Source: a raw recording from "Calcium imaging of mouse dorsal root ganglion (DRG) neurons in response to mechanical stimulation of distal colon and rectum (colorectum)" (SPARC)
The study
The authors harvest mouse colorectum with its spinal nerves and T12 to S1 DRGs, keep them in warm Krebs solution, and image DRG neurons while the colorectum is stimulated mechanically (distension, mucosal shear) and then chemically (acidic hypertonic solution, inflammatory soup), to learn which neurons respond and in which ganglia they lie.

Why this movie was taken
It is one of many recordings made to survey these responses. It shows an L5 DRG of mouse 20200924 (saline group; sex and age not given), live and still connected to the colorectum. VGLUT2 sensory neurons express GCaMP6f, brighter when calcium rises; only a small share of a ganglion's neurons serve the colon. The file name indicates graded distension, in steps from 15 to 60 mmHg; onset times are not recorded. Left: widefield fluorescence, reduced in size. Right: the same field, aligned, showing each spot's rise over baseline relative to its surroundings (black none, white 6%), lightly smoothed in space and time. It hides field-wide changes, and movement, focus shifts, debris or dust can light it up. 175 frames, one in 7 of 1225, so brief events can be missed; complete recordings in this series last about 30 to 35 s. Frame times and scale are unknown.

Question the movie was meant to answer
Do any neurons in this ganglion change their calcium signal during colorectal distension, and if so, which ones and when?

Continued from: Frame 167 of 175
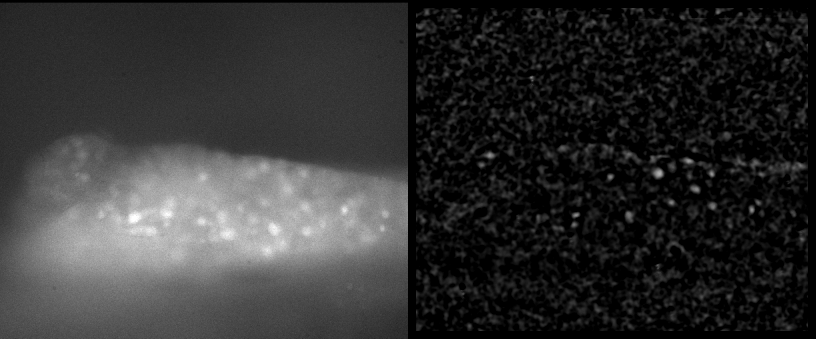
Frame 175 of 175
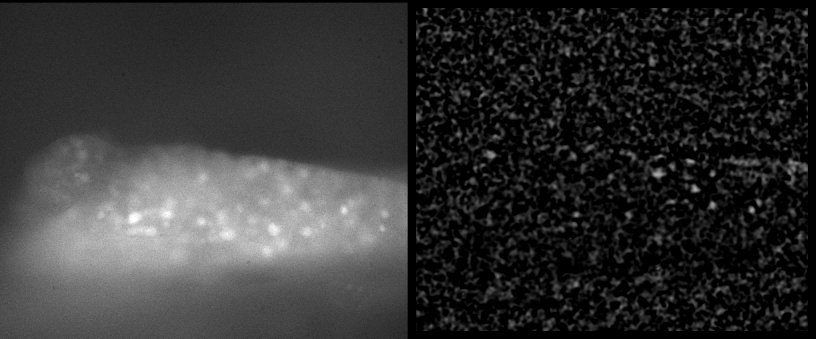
The same dozen or so neurons hold their shared rise to the end of the recording, and none fires a transient that sets it apart. Over this last 1.5 s or so, if the recording has the usual length, the soma that led the rise stays brightest, still well above the others, but neither climbs nor decays. The upper edge stays lit with the group, while the thin rim near the lower margin fades, so the tissue is probably still shifting slightly. The final frame looks noisier only because the speckle grows everywhere, probably because smoothing has fewer frames to average there.

Across the movie, the somata rose and fell with tissue position or focus, through four growing displacements of similar length. Other L5 recordings made during distension shift at the same points, so the pressure steps probably caused them, although no pressure trace is available. No neuron can be named as a responder; the leading soma is at most a weak, late candidate. In an earlier survey only 0.9% of recorded colorectal afferents lay in L5 [PMC6513768], so silence is unsurprising, but weak, brief or out-of-plane responses could have been missed.

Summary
DRG somata can report activity at their distant endings: gut stretch triggers spikes, spikes reaching the soma admit calcium, and GCaMP6f brightens. Here, tissue movement dominated instead. Assuming 30 to 35 s in total, about a dozen main-body and small-lobe neurons began above baseline, held for about a second, then faded together from frame 8 as the ganglion was displaced. They rose together again near 6, 12.5 and 18 s, each time as it slipped back, and each rise collapsed about a second later at the next displacement (frames 40, 73 and 105-106). A last rise built from about 26 s to the end.

The displaced holds, at about frames 8-31, 40-64, 73-96 and 105-129, each lasted 4 to 5 s, and displacement grew at every one, from about half a soma's width to nearly two. In an earlier study with this kind of preparation, distension came as 5 s steps of 15, 30, 45 and 60 mmHg [PMC6513768]. A second L5 recording from this mouse moves by nearly the same amounts at the same points, and an L5 ganglion from another mouse moves less at nearly the same points. These cycles are therefore very probably the four pressure steps pulling through the attached nerve. During the holds the junction soma and several lower-margin somata brightened, clearly from the second hold onward, while main-body somata darkened, with rims in the fourth, as defocus predicts.

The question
The movie answers this only partly: no neuron can be confidently named as a distension responder. The main-body and lobe neurons read high before, between and after the presumed steps, together with the tissue edge, so movement explains them best. The junction soma and the lower-margin group are raised during presumed distension, but they change when the ganglion moves, stay level within each hold and follow its displacement almost linearly (about 97% of the junction soma's variation). A genuine responder in the other mouse's L5 ganglion behaves differently: one soma climbs by over 6% after a step begins and takes about 4 s to fade. A third weak candidate is the soma beneath the upper edge, which led the last rise and ended about 1% above what its neighbours predict. That departure appears around or after the fourth step and never decays, so a lasting focus change could also explain it. Isolated transients near 5% would probably have been noticed; those below about 3%, brief or out of plane could be hidden, and a response exactly in step with the movement cannot be separated from it. Without a pressure trace, exact onsets cannot be assigned. A lack of clear responders fits an earlier survey in which only 7 of 791 colorectal afferents lay in L5, all high-threshold [PMC6513768].

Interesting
1. The ganglion moved in four regular cycles of growing size, shared with other L5 recordings. Distension very probably pulls it through its nerve; I am confident of the timing and fairly confident of the route. A synchronised pressure trace, distension after slackening or cutting the nerve, and a calcium-insensitive fluorophore would test this.

2. The junction soma brightened more at each step. That is what a high-threshold afferent might do, but its signal follows displacement so closely, at rest as well as during the holds, that I have low confidence. Volumetric or ratiometric imaging, repeated steps, nerve block and retrograde tracing from the colon would separate these.

3. Somata in different parts of the ganglion changed in opposite directions with each displacement, most clearly at frame 106, suggesting that it tilts under load. Traction might itself excite DRG neurons or their axons, producing false responders. Tilt is fairly likely; excitation is speculation, with no evidence here. Pulling the nerve without distending the gut, while recording spikes and motion-corrected calcium, would test it.

